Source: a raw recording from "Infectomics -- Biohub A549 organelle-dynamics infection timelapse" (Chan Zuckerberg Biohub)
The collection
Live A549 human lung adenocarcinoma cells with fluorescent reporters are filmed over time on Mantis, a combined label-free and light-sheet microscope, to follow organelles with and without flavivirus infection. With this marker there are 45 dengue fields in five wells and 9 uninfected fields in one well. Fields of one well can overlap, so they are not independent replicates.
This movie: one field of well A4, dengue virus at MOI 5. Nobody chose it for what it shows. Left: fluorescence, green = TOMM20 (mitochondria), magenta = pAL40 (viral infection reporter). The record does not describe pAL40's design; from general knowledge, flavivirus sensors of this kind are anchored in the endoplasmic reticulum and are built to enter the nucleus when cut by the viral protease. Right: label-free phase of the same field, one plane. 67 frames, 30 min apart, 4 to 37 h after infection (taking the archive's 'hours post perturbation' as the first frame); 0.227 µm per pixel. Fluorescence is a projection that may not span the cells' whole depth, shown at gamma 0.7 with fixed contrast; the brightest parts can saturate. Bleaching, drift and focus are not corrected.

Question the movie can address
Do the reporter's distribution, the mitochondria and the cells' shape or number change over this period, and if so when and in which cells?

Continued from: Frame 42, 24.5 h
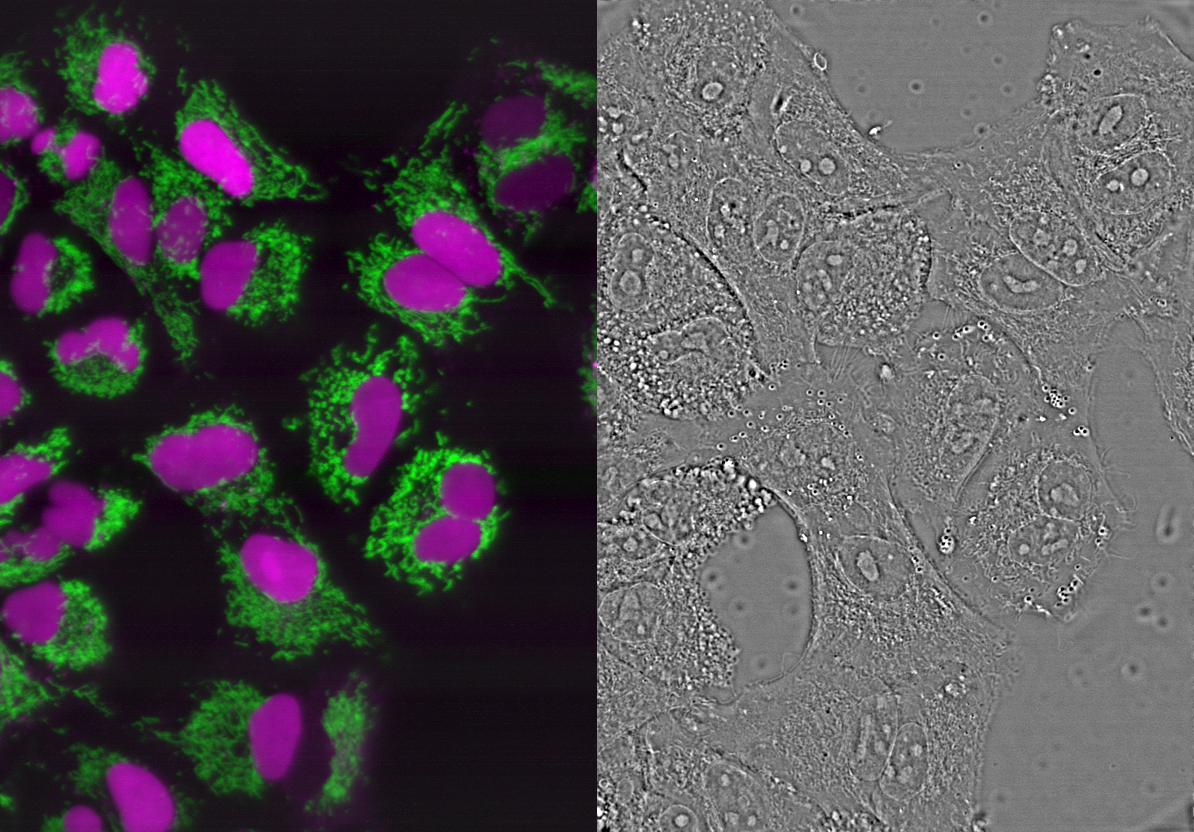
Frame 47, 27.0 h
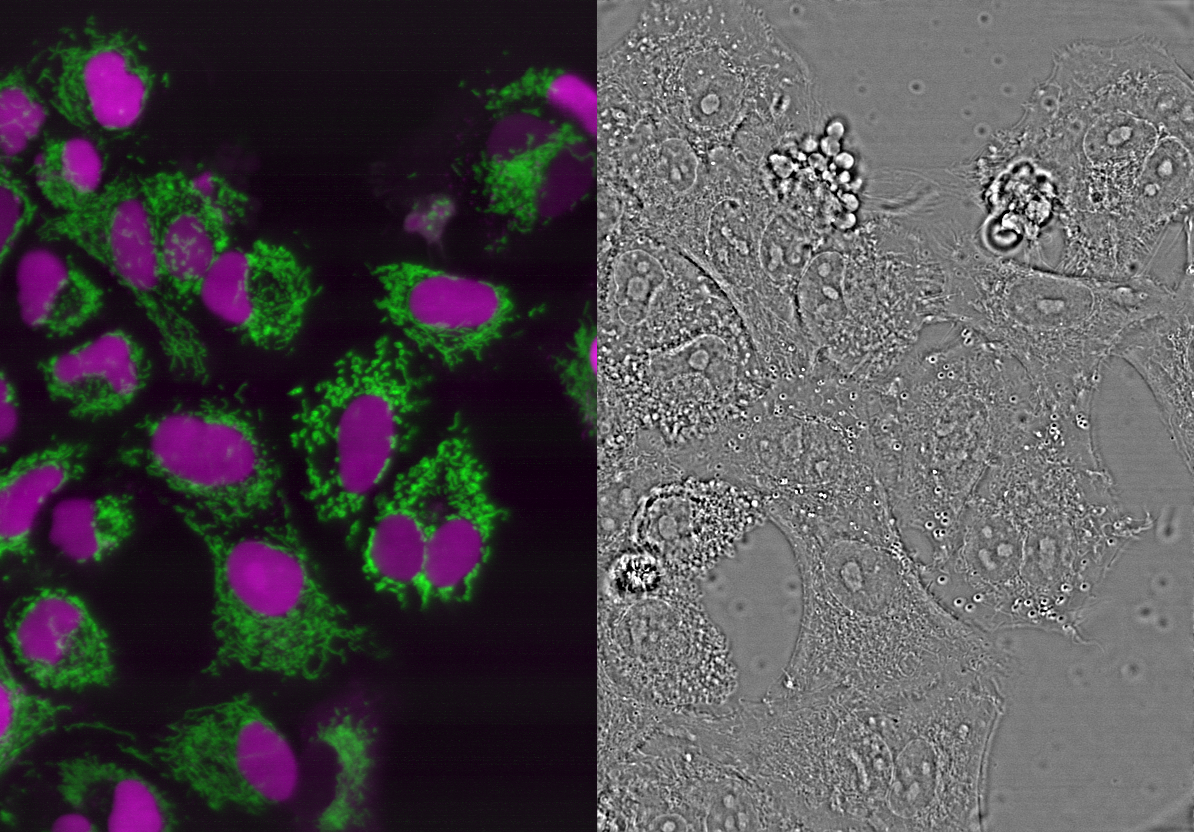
Cell death now begins in view: three cells collapse one after another, each within about 30 min. The small cell that had settled beside the gap cell turns into a blebbing mass by 25.0 h and its nuclear pAL40 is gone by 25.5 h, while the gap cell itself survives. The upper cell of the overlapping bright-nucleus pair near the right-hand island follows by 25.5 h, and the brightest upper-island cell by 27.0 h. The last two kept tubular mitochondria and bounded nuclear pAL40 until the preceding frame, then lost nearly all fluorescence, leaving small remnants. Unlike mitosis, no daughters respread. Sudden blebbing and shrinkage suggest apoptosis; lifting out of the imaged depth or membrane rupture could explain the lost signal. Dengue-triggered death is plausible, but light stress is not excluded, and other bright-nucleus cells survive.

The surviving thick-mitochondria cell now carries shorter, separate pieces, probably from fission. Its neighbouring daughters' adjoining nuclei move together within shared mitochondria, favouring a binucleate cell. The left-edge daughter's small separate nuclear body persists to 26.5 h and is only hidden or out of view at 27.0 h, so lobe and micronucleus both remain possible. A very bright-nucleus cell slides in from the right edge. Both markers dim together from 25.5 to 27 h, as they also do in uninfected fields, so this step is imaging rather than biology.

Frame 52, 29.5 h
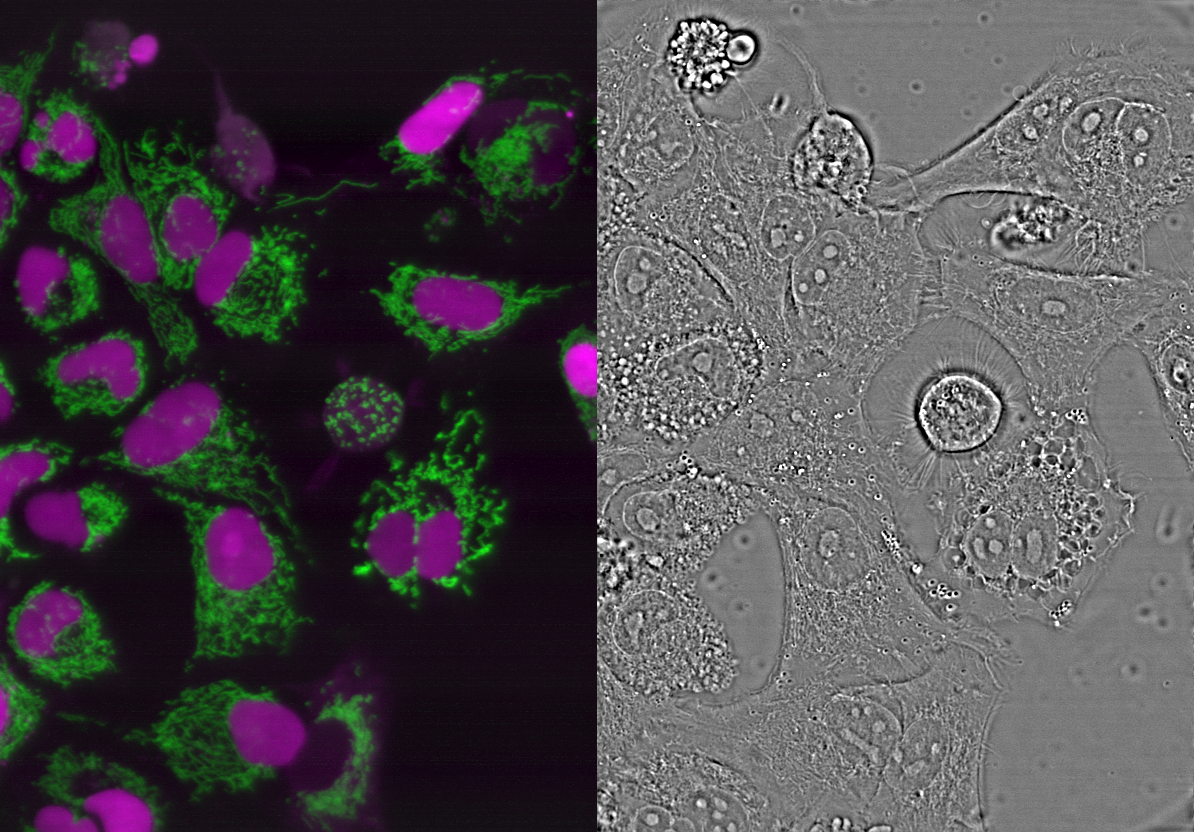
Death and division now run side by side. The uppermost bright-nucleus cell is spread with tubular mitochondria at 28.0 h, then blebs by 28.5 h: TOMM20 fades and pAL40 collapses into dense globules, favouring apoptotic nuclear fragmentation. The right-hand dead cell swells into a smooth body at 28.0 h with diffuse pAL40, then loses it by 28.5 h, as expected if its membrane ruptured (secondary necrosis). The upper-island dead cell regains diffuse pAL40, so its earlier fluorescence loss was probably partly lifting out of the imaged depth.

The remaining thick-mitochondria cell enters mitosis between 28.5 and 29.0 h, losing bounded nuclear pAL40 and rounding on retraction fibres, its short mitochondria scattered; it is undivided at 29.5 h.

Its binucleate neighbour fills with clear vacuoles from 28.5 h while its mitochondria become longer and thicker; stress or swollen endosomes are guesses. The left-edge daughter's nucleus again shows small separate pAL40 bodies beside the main one from 28.5 h, without cell collapse, so its odd nuclear form has lasted for hours. The bright cell that came in from the right edge stretches, and mitochondria line a thin process crossing the gap.

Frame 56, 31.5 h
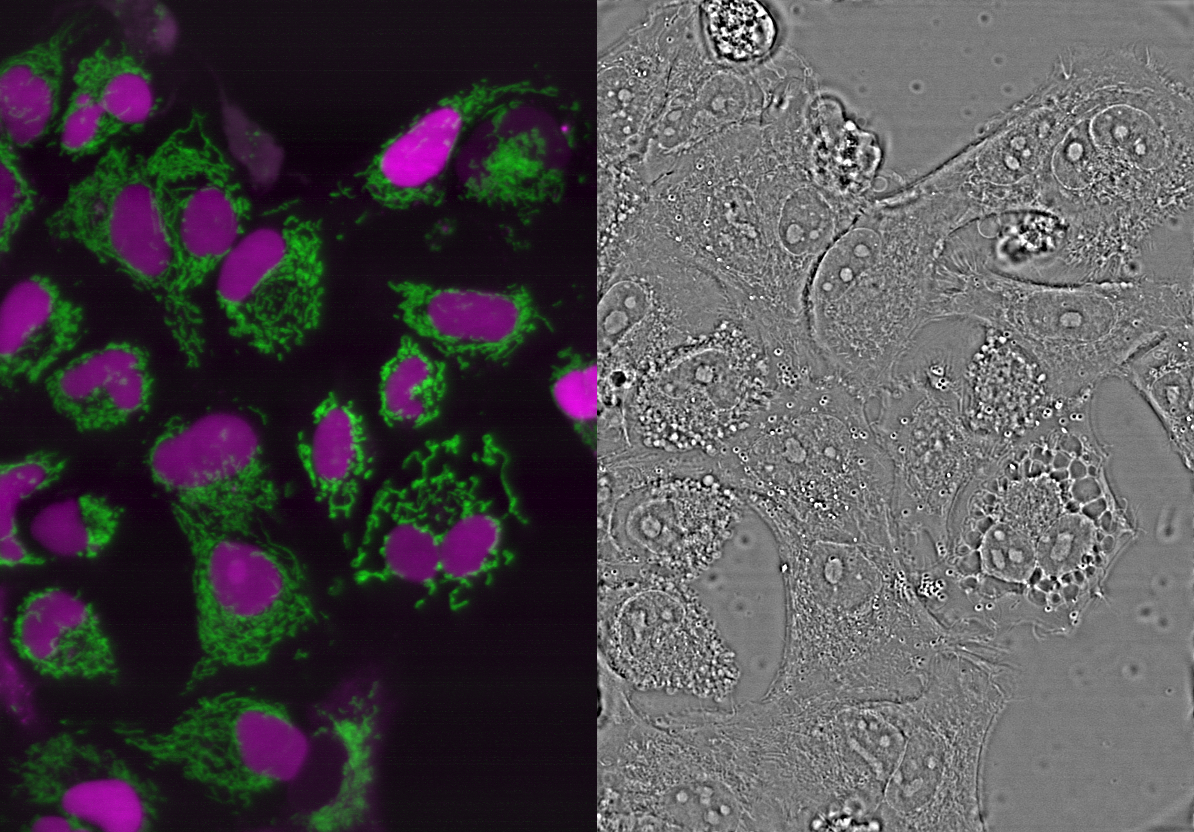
The rounded thick-mitochondria cell completes division, though it stays round for about 1.5 h, from 29.0 through 30.5 h. Its neighbour (18.0-19.0 h) and the gap cell (15.5-17.0 h) were also slow, whereas the other divisions followed in view had split by the frame after rounding. A spindle-checkpoint delay is possible in these three cells, but nothing here reports it. Two daughters appear by 31.0 h with mitochondria still in short pieces. By 31.5 h both have flattened, pAL40 fills bounded nuclei again, and mitochondria surround them, so envelope reassembly and reporter import take roughly 30 min.

The binucleate cell stays attached while its vacuoles enlarge into a peripheral ring. Its thick mitochondria bend between the vacuoles and its nuclei keep pAL40, so this is not yet membrane failure; swollen endosomes or macropinosomes are guesses.

The mitochondrial strand across the gap breaks into short pieces by 30.0 h and largely withdraws as its bright-nucleus cell becomes less stretched. The several-lobed upper-island nucleus resolves into two main bodies without collapse.

The upper-island dead cell shrinks and loses pAL40 gradually, fitting leakage. A granular body reaches the lower edge at 31.5 h, its identity unclear; other bright-nucleus cells keep tubular mitochondria.

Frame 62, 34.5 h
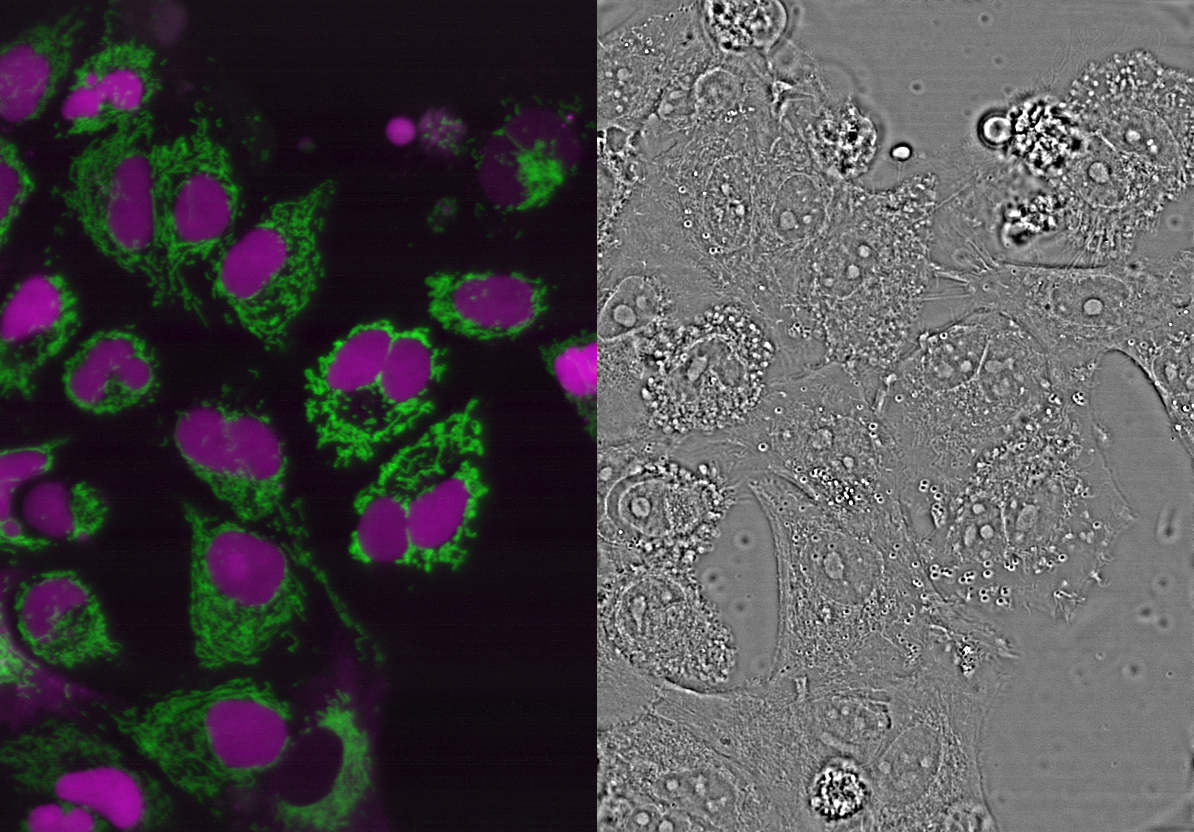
Another bright-nucleus cell dies, this time the stretched one at the upper right. It keeps tubular mitochondria and a bounded nucleus through 33.0 h. By 33.5 h it is a blebbing mass with pAL40 shrunken into a compact body and most TOMM20 gone, fitting apoptosis. Its upper-island neighbour then loses its taut, concave edge and sends a ruffling margin and mitochondria into the vacated space, probably as shared tension is released.

The thick-mitochondria daughters from 31.0 h come back together. By 33.0 h one mitochondrial ring surrounds both nuclei, and they stay paired. This repeats what their neighbours did, so late cytokinesis failure or fusion now looks likelier in both pairs, though tight overlap remains possible.

The older binucleate cell's vacuoles shrink and largely disappear by 34.5 h, while its mitochondria draw in. Its swelling was therefore reversible, not a step into death.

One lower-edge cell keeps its nucleus darker than the surrounding pAL40 haze, so reporter relocation is still not universal. The granular body there lacks clear TOMM20, favouring a dead cell.

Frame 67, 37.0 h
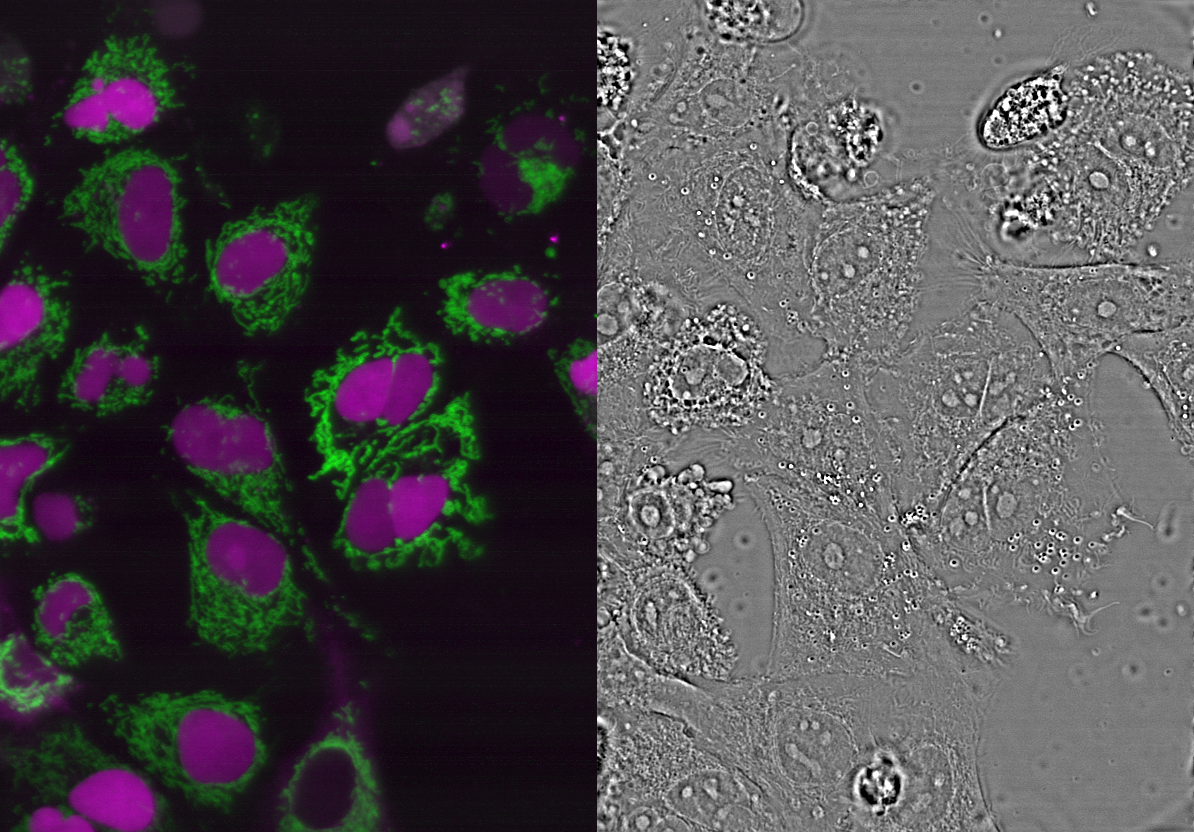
Cell death continues to the end of filming, with no clear mitosis in view. The central upper-island cell still had tubular mitochondria and bounded nuclear pAL40 at 34.5 h. It contracts by 35.0 h and by 35.5 h is a rounded ghost almost without fluorescence, fitting death with membrane rupture. The upper-left corner cell blebs at 36.5 h with pAL40 in globules, suggesting apoptosis. The gap cell blebs at its margin from about 35 h and loses most of its surrounding TOMM20 by 37.0 h, but keeps bounded nuclear pAL40, so its fate is unresolved.

Both paired-nucleus cells persist. Mitochondria squeeze between their pressed-together nuclei, while a distinct border separates the two cells, further favouring binucleation.

The lower-edge cell still excludes pAL40 from its nucleus, now ringed by mitochondria. A second cell, moving in from the left edge, also carries bright pAL40 among its mitochondria and a darker nucleus, so a minority of cells had not relocated the reporter even at 37 h. Overall, nuclear pAL40 rose unevenly from about 8 h and deaths began at 25 h, usually without prior mitochondrial collapse. The collection's uninfected fields show no such nuclear rise, so viral cleavage of the reporter is well supported; that dengue also triggers these deaths is plausible, not shown.

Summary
A549 cells keep cycling while pAL40 relocates, and cell death follows many hours later. At 4 h pAL40 is mainly cytoplasmic, with haze over some nuclei. From about 8 h it builds up in nuclei, cell by cell; the earliest responders are brightest at about 12-19 h and then dim, while late ones rise until about 25 h. Nuclei in a second infected well brighten too, a few hours later. In four uninfected fields (one well) nuclei stay darker than the cytoplasm. An ER-anchored dengue reporter in other work also enters nuclei from about 8 h, but not in mock-infected cells [PMC9640912]. Viral cleavage is therefore the best explanation, although pAL40's design is not recorded. Cells with bright nuclei still divide. Bounded nuclear pAL40 disappears at mitosis, probably with envelope breakdown, and returns as daughter nuclei reform. Nine divisions finish in view, the last at about 31 h. TOMM20 marks mitochondria that fragment in mitosis, lengthen afterwards and shift around bent nuclei, but generally stay tubular. From 25 h individual cells bleb and collapse, often within 30 min. About seven have died by 37 h, most after keeping tubular mitochondria until the preceding frames. Blebbing and pAL40 globules suggest apoptosis, and loss of fluorescence in some suggests later membrane rupture.

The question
Largely answered for the reporter, partly for the rest. Reporter distribution clearly changes: 4.0, 10.0 and 17.5 h show mainly cytoplasmic pAL40 becoming nuclear, strongly in the elongated central and large lower-island cells, later and more weakly in the second pair of daughters, and not in the right-hand binucleate cell or two cells at the lower and left edges (37.0 h). Mitochondria change mostly with division and movement, without general collapse; overall TOMM20 fades by about half, but it fades similarly in uninfected fields, so this is probably bleaching or imaging. Cell shape and number change through division (4.5-31 h), nuclear bending (clear by 17.5 h) and death (25.0, 25.5, 27.0, 28.5, 33.5, 35.5 and 36.5 h). Movement across the field edge prevents a reliable net count. Collapsing cells look rarer in uninfected fields, which supports dengue-triggered death, but they come from one well and were not counted cell by cell. Viral staining would be needed to settle the cause.

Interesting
1. Daughters of both thick-mitochondria cells separate, then pair their nuclei inside one mitochondrial ring (24.5, 37.0 h). Late cytokinesis failure or fusion is possible. I am moderately confident of binucleation, but it is probably not viral: cells with two or more nuclei pressed together inside shared mitochondria also occur in uninfected fields, and the right-hand binucleate cell never relocates pAL40. A membrane marker and midbody imaging would show how the pairing arises.

2. Nuclei become kidney-shaped or lobed, with mitochondria in the concavity (17.5, 24.5 h), and some bends reverse. The second infected well shows strongly lobed nuclei as well, while uninfected nuclei are mostly oval with milder indentations, although dim nuclei are harder to outline. Flaviviruses gather ER into a perinuclear compartment in other work [PMC10754076]; that it bends these nuclei is a guess. Staining ER, Golgi, double-stranded RNA and lamin, and perturbing microtubules or actin, would separate viral from cytoskeletal causes.

3. Reporter response may track fate. The lower-edge excluder and the dim right-hand binucleate cell survive to 37.0 h, while most dying cells had nuclear pAL40. Confidence is low: few cells were followed, and many bright cells survive. Escape from infection or weak reporter expression could explain the difference. Tracking single cells across wells, then staining for NS3 and cleaved caspase-3, with protease-inhibitor and uncleavable-reporter controls, would test it.

